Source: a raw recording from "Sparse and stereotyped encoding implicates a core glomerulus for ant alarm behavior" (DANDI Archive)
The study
The authors image odour-evoked calcium responses in the antennal lobe, the first smell centre of the brain, in living clonal raider ants (Ooceraea biroi). They ask how alarm pheromones are represented across glomeruli and how alike this is between individuals. Stimuli across the collection are four alarm pheromones, general odorants and paraffin oil as negative control.

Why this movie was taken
It is one trial of the unilateral alarm pheromone set, not chosen for what it shows. A worker 92-99 days into adulthood received 12% 4-methyl-3-hexanol from 2.3 to 7.3 s. Olfactory sensory neuron axons express GCaMP6s (brighter when calcium rises; Orco-QF2 driving QUAS-GCaMP6s). Right antennal lobe; up is lateral, right is anterior, though the picture may be rotated or mirrored. Left: fluorescence, dim planes brightened. Right: rise over the first two volumes, black 0% or less, white +150%; falls are not shown. Two-photon maximum projection of 8 of 33 planes, 35-140 µm deep, so depths overlap. 40 volumes, about 1.2 s apart, 0 to 47.18 s; 0.385 µm per pixel. Sideways movement was corrected; depth drift and bleaching were not, and movement can give speckle, patches or bright edges on the right.

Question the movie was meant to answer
Does fluorescence in the antennal lobe change around the odour pulse, and if so where, when and for how long?

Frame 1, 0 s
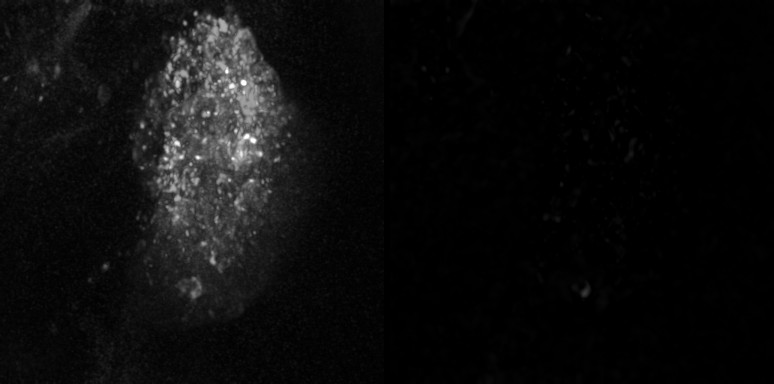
The antennal lobe is at rest, before any odour arrives. Olfactory sensory neurons in the antenna send their axons here, and in ants generally, axons carrying the same odorant receptor converge on one glomerulus, where they synapse onto projection neurons and local interneurons. Clonal raider ants have about 500 glomeruli, reflecting their many receptor genes. Odour opens Orco-containing receptor channels, the neuron fires, and calcium enters its terminals and brightens GCaMP6s, so this movie reports sensory input to the lobe rather than its output.

The 4-methyl-3-hexanol pulse will test which terminals respond to an alarm pheromone. In earlier work on this species, alarm pheromones activated only a few glomeruli, so a sparse response is plausible.

For now, the axons' resting GCaMP6s fluorescence outlines an oval lobe filled with bright puncta, probably terminal swellings, though some may be autofluorescent. Individual glomeruli blur together because depths overlap. The rise map is nearly empty, as expected when this volume is itself half of the baseline. The faint streaks and one brighter spot in a small cluster near the presumed medial end show only a difference from the next volume: slight movement or spontaneous firing could explain them.

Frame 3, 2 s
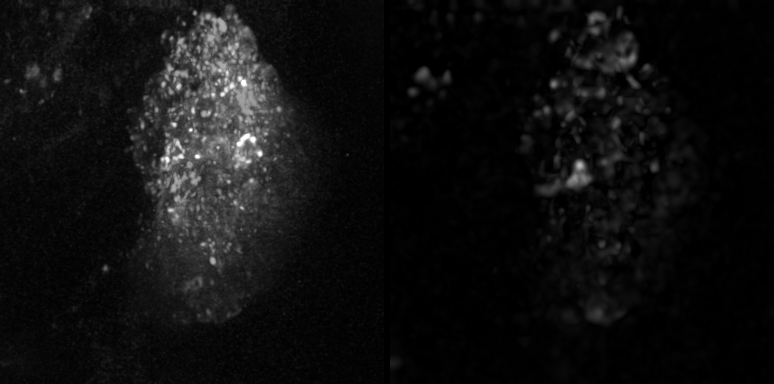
The odour has probably not yet driven any receptors: this volume starts about 2.4 s into the recording, some 0.1 s after the pulse command, and air must still carry it to the antenna. A related study of this species reports a 3 s delay between trigger and odour (PMC11265976), though the recorded time here may already allow for some of it. The olfactory axon terminals nevertheless show scattered rises. The strongest is a compact, glomerulus-sized patch midway along the lobe, with a weaker arm toward one side, and a broader zone brightens near the lateral end. Calcium entry into axons sharing a 4-methyl-3-hexanol-sensitive receptor is possible, but would have to be almost instantaneous, so the patch is a weak candidate.

The brain has probably shifted in depth instead. Structures outside the lobe brighten as well, the medial end gains a sharper outline, and its small cluster fades. That cluster was already fading at 1 s, before odour, as a ring of bright terminals sharpened mid-lobe, so slow drift now looks likelier than firing for its initial spot. A real response should persist in one place, then decay.

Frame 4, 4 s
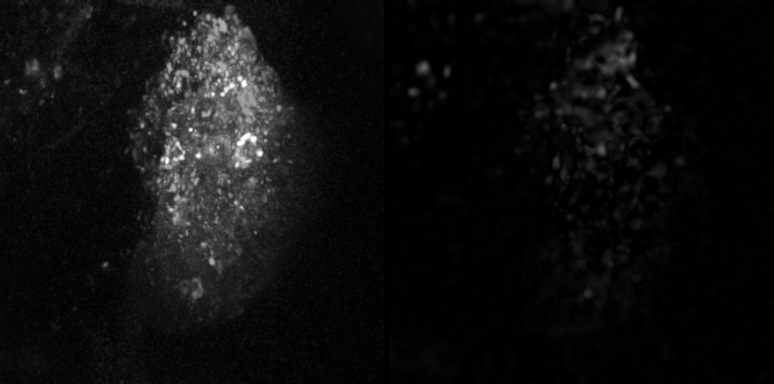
The olfactory axons show no convincing odour response yet, although this volume begins roughly 1.3 s into the commanded pulse. The compact mid-lobe patch, my earlier candidate, has vanished while odour should still be flowing. Receptor neurons responding to a sustained odour usually keep some calcium in their terminals, and GCaMP6s itself decays over about a second or more, so near-complete loss in one volume fits poorly with a response. At the same time the small cluster near the medial end returns and the sharp medial outline softens, so the brain has probably moved back toward its starting depth; I now read that patch as mostly movement.

A weak, patchy rise remains among terminals at the lateral end. It could be early, modest calcium entry, but spots outside the lobe stay raised too, so residual displacement is as likely. Delayed odour arrival or slow indicator rise could still hide a response.

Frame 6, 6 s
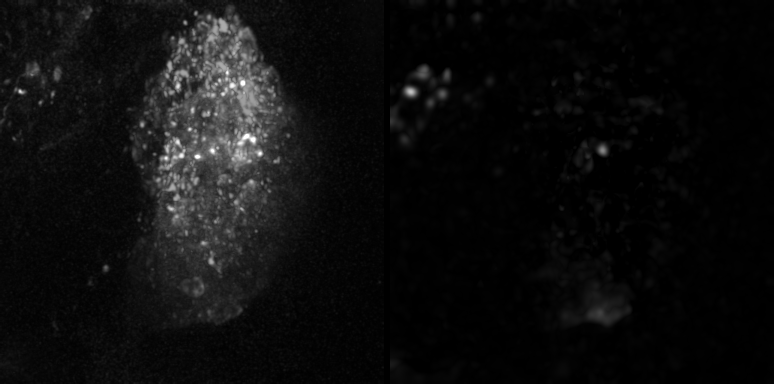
The olfactory axons still show no clear response to 4-methyl-3-hexanol, although this volume begins about 3.7 s into the commanded pulse. The weak rise at the lateral end has almost gone while odour should still be flowing, which argues against the early calcium entry I allowed for at 4 s. The mid-lobe patch first seen at 2 s came back at 5 s, at about half its earlier strength, and is gone again; a rise that switches on and off between single volumes fits movement better than GCaMP6s in driven terminals.

The brain has probably moved in depth again. The medial edge brightens as its outline sharpens, its small cluster now resembles a hollow ring, part of the bright mid-lobe ring of terminals is lost, and structures outside the lobe brighten most. A broad medial calcium rise remains possible, but this one arrives with new anatomy, much as at 2 s.

One mid-lobe punctum, strongest at 5 s, stays bright. It could be a few terminals of active axons, but it looks smaller than a glomerulus, so a bright swelling or autofluorescent granule moving into the imaged depths is as likely. Whether it decays after 7.3 s will be informative.

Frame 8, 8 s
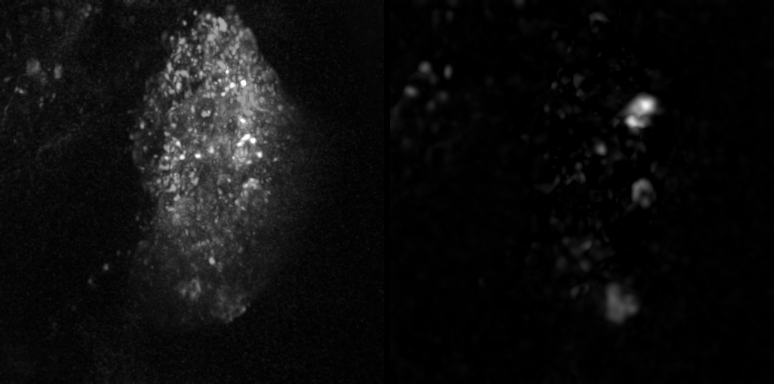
Olfactory axons now very probably carry a response to 4-methyl-3-hexanol. Two glomerulus-sized territories along the presumed anterior side of the lobe, each about 7 to 10 µm across, were quiet at 6 s, rose together at 7 s and strengthened in place by 8 s. The more lateral one, split into two adjoining parts, rises most, and its neighbour brightens as a ring. This sparse, compact pattern fits calcium entering the terminals of axons that share one or a few receptors, and structures outside the lobe fade meanwhile, unlike in the earlier movement.

The 7 s volume begins just as the commanded pulse ends, but such a lag looks usual: in a second trial of this odour in the same ant, the same two places brighten at 7 to 8 s, and similar anterior territories do so in two other ants. Delayed odour arrival plus slow GCaMP6s rise probably explains it.

The medial edge patch has strengthened and become more compact since 6 s. The second trial shows it too, so it may be a third responding territory, although the medial hollow ring beside it has broken into a cluster and drift could distort its strength. The mid-lobe punctum dims only partly, which settles nothing.

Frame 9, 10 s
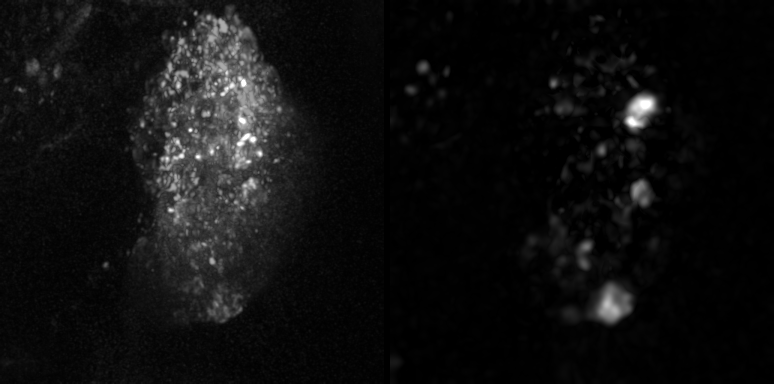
Olfactory axons in the two anterior territories carry a growing response to 4-methyl-3-hexanol, some 2.4 s after the commanded pulse ended. The lateral one keeps its two-part form and its mean GCaMP6s rise grows by a good third, its brightest part passing +150%. Its neighbour grows by about half as its ring fills in. The brain has moved a little as well, because the small medial cluster dims. Territories that stay in place and keep rising through such a shift fit calcium in glomerular terminals better than displacement does. Odour arriving late, continued receptor firing and the slow indicator could each let the signal climb after the command ends.

The medial edge patch more than doubles and fills out to glomerular size, about 10 µm across. It is probably a third responding territory, since it rises in the same place in a second trial of this odour and in one of 4-methyl-3-heptanol in this ant. Because the neighbouring cluster dims at the same moment, part of this jump could still be a change of depth. A paired spot nearby is new and needs to persist. The mid-lobe punctum changes little, so it still looks unrelated to odour.

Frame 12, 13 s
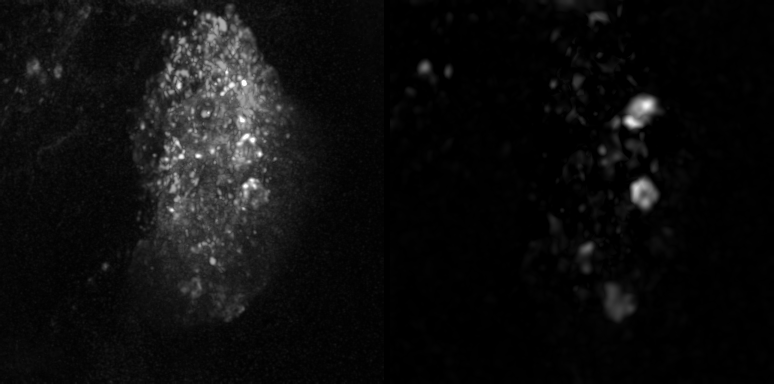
Olfactory axons in the lateral anterior territory have passed their peak. Their GCaMP6s rise was highest at about 11 s and has fallen by more than a quarter by 13 s, about 6 s after the commanded pulse ended, with its two-part form intact. GCaMP6s decay alone, about a second or more, would be unlikely to hold it this high, so lingering odour or continued receptor firing probably contributes.

Its neighbour is still rising, with gains at 11 s and again at 13 s, when it opens into a fuller ring. In honeybees, sensory axons end mainly in the outer region of each glomerulus (PMC4148592), so the ring could be an optical section through responding terminals. The small medial cluster reappears in that same volume, so the depth has changed. The section now resembles the one at 8 s, however, where this territory was less than half as bright, so a slower calcium rise in axons carrying a different receptor is likelier than displacement alone.

The medial edge patch drops abruptly in the same step, to near its 8 s level. Part of its surge at 10 and 11 s was therefore probably a depth effect, though true decay may contribute. The paired spot beside it has persisted but is fading, so it remains a tentative, weak response.

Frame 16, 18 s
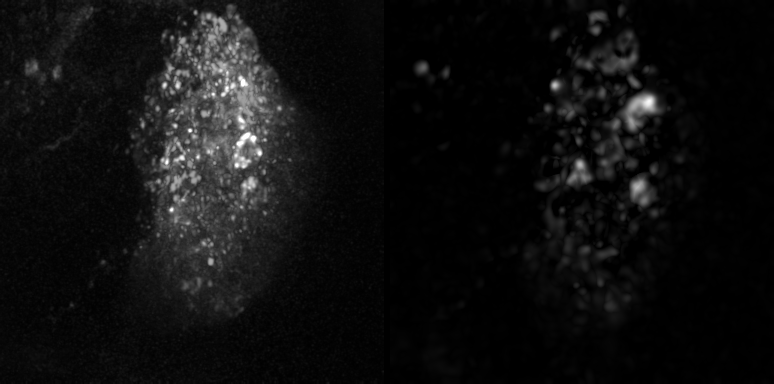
Olfactory axons in the lateral of the two anterior territories still show high GCaMP6s fluorescence nearly 11 s after the commanded pulse ended. Its mean has scarcely changed since 13 s, but its more medial part has lost about a third while the other part holds, so the two merge into a hook; they may be separate glomeruli or parts of one. Lingering odour or continued firing could sustain the signal. The same territory fades just as slowly in a second trial in this ant, so the long tail does not by itself argue for displacement. Its neighbour loses about a third of its rise by 15 s, along with its open ring, then holds to 18 s; calcium may be beginning to clear, though a changed optical section could account for the step.

The medial edge patch rebounds at 15 s, then nearly vanishes by 18 s. The reversal fits a depth shift, but the overall loss fits a third, faster-fading response; the second trial shows the same early, uneven decline. Its paired spot also fades.

From 16 s small rises spread across the lobe, strongest mid-lobe and toward the lateral end, while the bright mid-lobe ring of terminals becomes more complete. That is probably movement again, rather than odour input recruiting many glomeruli this late.

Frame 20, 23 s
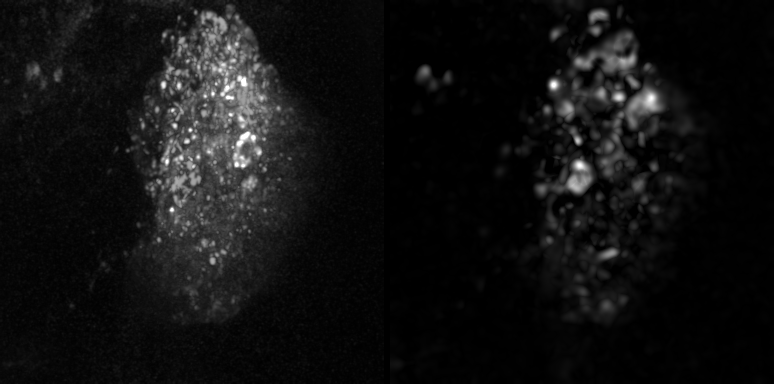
Olfactory axons in the more medial of the two anterior territories are probably clearing their calcium. Their GCaMP6s signal falls step by step from 18 s, fastest at first, to about 30% of its peak at 23 s, nearly 16 s after the commanded pulse ended. A gradual fall fits waning receptor firing and calcium extrusion, but a fibre outside the lobe fades over the same volumes, so slow depth drift may contribute.

The lateral territory dims only slightly, and its brightest part persists. The axons of the two territories probably carry different receptors, and those of the lateral one may adapt or lose the odour more slowly.

The mid-lobe patch abruptly fills out at 23 s while structures outside the lobe change shape, so a new optical section is likelier than late odour input. It is the same patch that flickered at 2 and 5 s, before any convincing response, which also points to displaced anatomy. A small spot beside the lateral territory, bright from 19 s, is too late to read confidently as odour-evoked.

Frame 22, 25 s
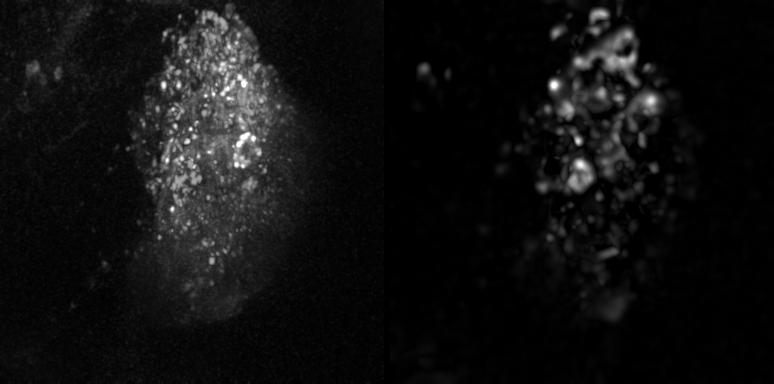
Olfactory axons in the lateral anterior territory are now clearing calcium as well. Their broad GCaMP6s rise loses over a quarter between 23 and 25 s, mostly in the first step, leaving a compact bright core some 17 s after the commanded pulse ended. Its more medial neighbour loses half of what remained. The lateral axons have therefore held their response longer, perhaps through slower adaptation or odour loss. The remaining core may be the most strongly driven terminals, or a bright swelling displaced into the imaged depths.

Small movements continue: the medial end loses its small spots at 24 s, then gains a diffuse patch at 25 s, and the cell-like structures outside the lobe dim. The lobe as a whole, however, now keeps almost the same optical section, and the mid-lobe patch holds steady. A fall confined to the two anterior territories is hard to explain by depth or bleaching, so it supports real calcium loss there. The mid-lobe patch and the lateral-end rise, emerging late and not decaying, better fit a brain settled at a different depth than ongoing sensory input.

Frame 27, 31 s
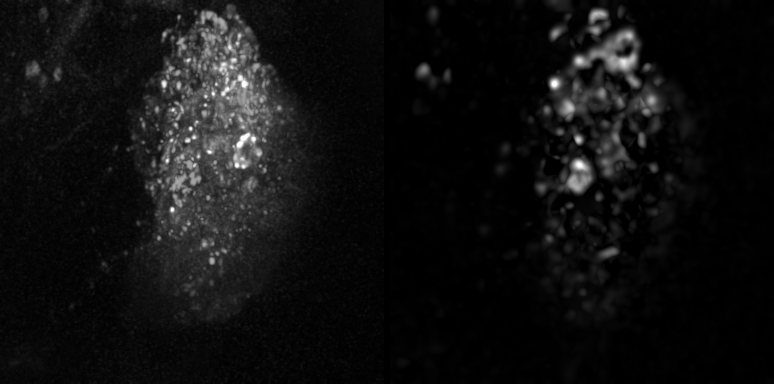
Olfactory axons in the lateral anterior territory continue to lose calcium, yet nearly 40% of their peak GCaMP6s rise remains about 24 s after the commanded pulse ended. Their compact core holds through 28 s, dims at 29 s, recovers partly at 30 s, then drops again by 31 s to a weaker, more diffuse rise. That uneven course is not the smooth decay expected of calcium clearance alone, and the last drop coincides with cell-like structures outside the lobe brightening, so small depth shifts probably add to it. The more medial neighbour stays dark, with no sign of renewed input.

Elsewhere the terminals barely change. The mid-lobe patch, the lateral-end rise and the small spot beside it keep their shapes without decaying, which strengthens the reading of lasting displacement there and sets them apart from the fading anterior territory. The diffuse medial patch seen at 25 s is mostly gone by 28 s, returns faintly at 30 s and fades again, so at this stage it looks like movement rather than late sensory firing.

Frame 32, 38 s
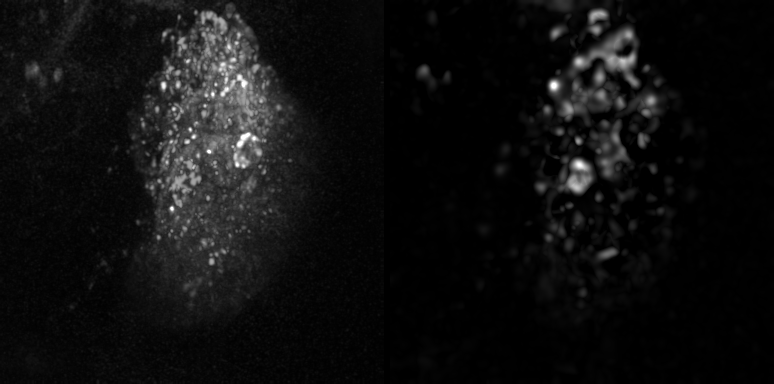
Olfactory axons show no new input about 30 s after the commanded pulse ended. The lateral anterior territory keeps its weak, diffuse form while its GCaMP6s rise sinks a little further, by about a sixth from 31 to 38 s, and its more medial neighbour stays dark. Since 23 s the lateral rise has roughly halved, with a time constant near 20 s. That is far slower than the indicator, so lingering odour, slowly waning firing or slow calcium extrusion may contribute, and part of the remainder could be a depth offset from the baseline volumes.

The rest of the pattern is nearly frozen. The mid-lobe patch keeps both its bright spot and its larger body. Fifteen seconds without decay, beside a territory that halved, further supports displaced anatomy over an odour response. The rise at the lateral end dims slightly, as do the cell-like structures outside the lobe; this shared, gradual change fits slow drift or bleaching better than calcium clearance from one set of axons. A faint medial haze at 36 s is mostly gone by 38 s, so it is not an event.

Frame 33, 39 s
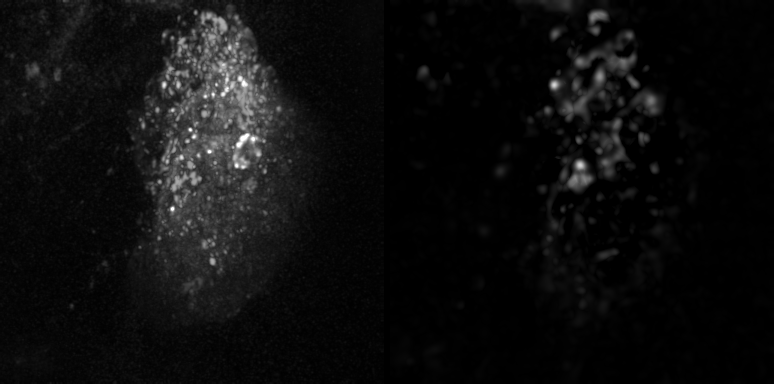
The olfactory axons probably did not change their firing here; the brain most likely shifted in depth, ending the long frozen period. GCaMP6s rises fall together in one volume across the mid-lobe patch, the lateral end and the small spot beside it, about 31 s after the commanded pulse ended. Axons carrying different receptors would be unlikely to clear calcium in step so late, after holding it for many seconds. The mid-lobe patch also changes shape, its bright spot separating from a narrower body. Meanwhile a thin fibre appears outside the lobe, the medial outline sharpens and the nearby medial puncta rearrange.

This supports reading the mid-lobe and lateral-end rises as displaced anatomy rather than odour responses. The lateral anterior territory keeps a weak, diffuse rise, with a slightly clearer arm, while much of the lobe dims. Since the optical section has changed, that is not evidence of renewed input, and its more medial neighbour stays dark.

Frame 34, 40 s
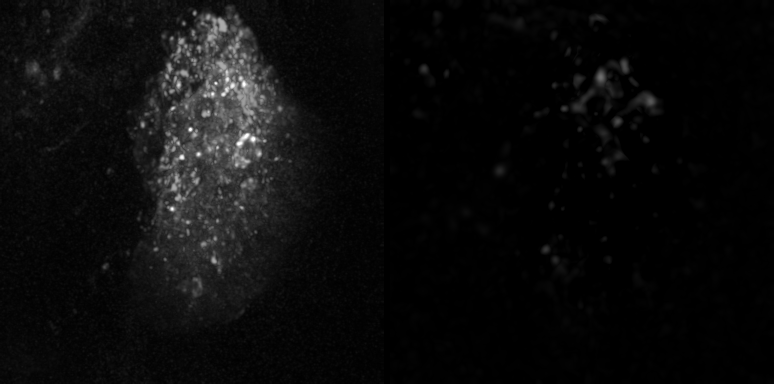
The antennal lobe has probably continued the depth shift that began at 39 s, and I see no sign that its sensory axons changed their firing. The mid-lobe patch, which held its GCaMP6s rise from 23 to 38 s, is gone within about one volume, some 33 s after the commanded pulse ended. The spot near the lateral end and much of the lateral-end rise collapse with it. The anatomy changes too: the bright mid-lobe ring of terminals loses part of its outline, and the medial cluster again resembles a hollow ring, a combination also seen at 6 s. The brain has therefore probably returned near that depth, and these late rises were most likely displaced anatomy.

The lateral anterior territory keeps a weak rise and its arm, although it was quiet at 6 s. If the depths truly match, a little residual calcium is possible, but an imperfect match could explain it equally well.

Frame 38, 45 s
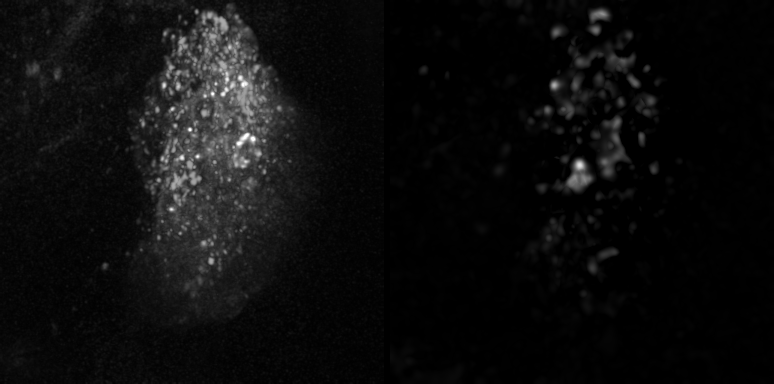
The antennal lobe has most likely shifted in depth again, and I see no good evidence of renewed odour input. The mid-lobe patch returns weakly at 41 s, then brightens mainly at 44 and 45 s. It regains its old form, a bright spot on a larger body, nearly 38 s after the commanded pulse ended. The spot beside the lateral end recovers too, and a broader patch between the mid-lobe and anterior territories fills in. Spontaneous firing could brighten particular terminals, but at 45 s the medial hollow ring is lost and the bright mid-lobe ring of terminals becomes more complete, as expected if a different section came into view.

The lateral anterior territory keeps a weak, fluctuating GCaMP6s rise and its arm through 44 s, then breaks into scattered puncta at 45 s. Because the break-up comes with the new section, it says little for or against residual calcium. The much stronger early rise there is the clear response.

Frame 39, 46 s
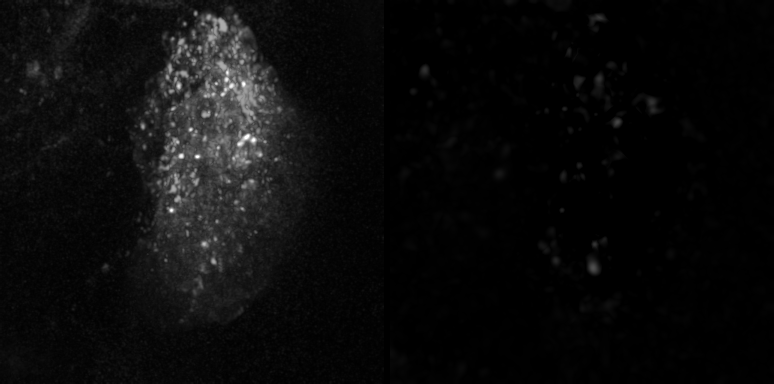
The antennal lobe has most likely jumped back in depth; its sensory axons probably did not stop firing together. Within one volume, nearly 39 s after the commanded pulse ended, GCaMP6s rises collapse across the mid-lobe patch, the broader patch beside it and the lateral end. The bright mid-lobe ring of terminals loses most of its lower outline, while a fibre appears outside the lobe and one medial spot brightens. Many receptor types clearing calcium in step is far less likely, so the 45 s rises were probably displaced anatomy.

The lateral anterior territory again shows a weak hook with its arm. It is now close to its level before the response, so little residual calcium can remain, and a depth offset could account for what is left.

Overall, the two anterior territories are very probably responses to 4-methyl-3-hexanol: both appeared at 7 s, the medial one had lost most of its rise by 23 s, and the lateral still kept nearly 40% of its peak at 31 s. A second trial in this ant repeats both, and repeats the medial edge patch, a probable third.

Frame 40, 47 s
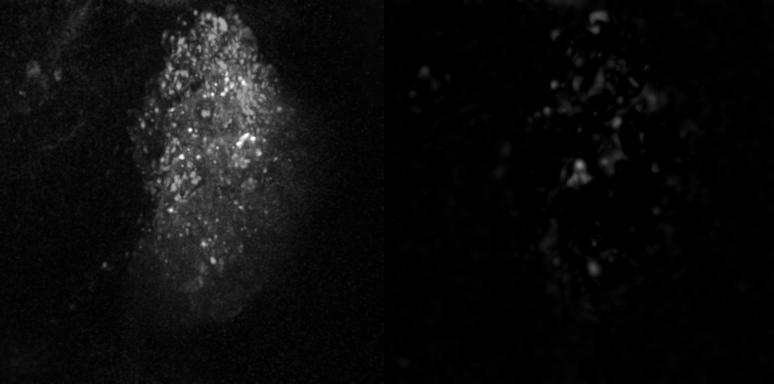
The antennal lobe has most likely swung back toward the depth it held at 45 s, so I read this last volume as movement rather than new sensory firing. The mid-lobe patch regains its spot-on-a-body form within one volume, nearly 40 s after the commanded pulse ended. Small rises return with it toward the lateral end, and the bright mid-lobe ring of terminals regains its lower outline. Spontaneous firing would be unlikely to appear and vanish repeatedly alongside the same change of anatomy.

In the lateral anterior territory, the weak GCaMP6s hook softens into a diffuse haze. Its form follows the optical section, so this late remainder is poor evidence for residual calcium.

The lobe thus ends with its odour responses essentially over and only depth-dependent rises left. The early anterior pair is very probably sparse sensory input, slow to fade: the same places answer in a second trial of this odour in this ant. A paraffin oil trial would still be needed to show that the odour itself, rather than the switch of air, drives them.

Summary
Olfactory sensory neurons bring odour signals from the antenna into the antennal lobe. In ants generally, axons sharing a receptor converge on one glomerulus, so calcium in their terminals, reported here by GCaMP6s, maps the receptors being driven. At rest the axons outlined a lobe full of bright puncta.

During the 4-methyl-3-hexanol pulse (2.3-7.3 s), early rises came and went with changes in anatomy and were probably movement. Two compact anterior territories then brightened at 7 s and kept growing. The more lateral peaked at about 11 s, exceeded +150% in its brightest part, and faded slowly, with nearly 40% of its peak left at 31 s. Its medial neighbour rose more slowly, peaked at about 13 s and had lost about 70% by 23 s. These are very probably axons of two or more receptor types, their signal prolonged by lingering odour or continued firing. A medial edge patch strengthened with them, peaked at 10 s and was mostly gone by 18 s; its strength fluctuated with depth, but it is probably a third response. Mid-lobe and lateral-end rises became sustained late, held to 38 s without decaying, then vanished and returned as the optical section changed, so they were probably displaced anatomy.

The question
Yes, in a few places. Fluorescence rose in two glomerulus-sized anterior territories, both quiet at 6 s, up at 7 s, and clear at 8 and 10 s. The medial one lasted until about 23 s; the lateral outlasted 31 s and was near its starting level by 46 s. While the lobe stayed at one depth from 23 to 38 s, the lateral rise halved and the mid-lobe patch did not change, which argues against drift or bleaching as the cause. A second trial of this odour in the same ant repeats both territories, with the same onset and slow fade, and two other ants show similar anterior responses starting at 7 to 8 s. Onset as the pulse ends therefore probably reflects delivery delay (3 s in a related study, PMC11265976) and slow indicator rise.

The medial edge patch, clear at 8 and 10 s, recurs in the second trial and in a 4-methyl-3-heptanol trial of this ant, so it is probably real, though its size is uncertain. The widespread pattern at 23 s is not convincing sensory input: much of it remained at 39 s, weaker, and some at 47 s. A paraffin oil trial is still needed to exclude a response to the change of air.

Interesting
1. The responding territories had different time courses: the medial edge faded first, the medial anterior territory rose and fell more slowly, and the lateral one lasted longest. Their axons may carry receptors with different affinity or adaptation. Confidence is moderate for the different timing and low for the cause. Repeated trials at several concentrations, with depth registration and odour-delivery measurements, would test this.

2. A mid-lobe ring of terminals was bright for much of the movie, clearest at 23 and 39 s and incomplete at 8 and 47 s. It may be one glomerulus whose sensory axons fill mainly its outer region, as in honeybees (PMC4148592). The ring is clear, its identity uncertain. A fine structural stack with synapsin staining would show whether it encloses a glomerular core.

3. Puncta were dense laterally, whereas the medial lobe was dimmer and smoother. Orco axons may be sparser there, have lower resting calcium, or simply lie deeper, where less light returns. Confidence is low. Anti-GFP and Orco staining, compared with unlabelled ants for autofluorescence, would separate these.

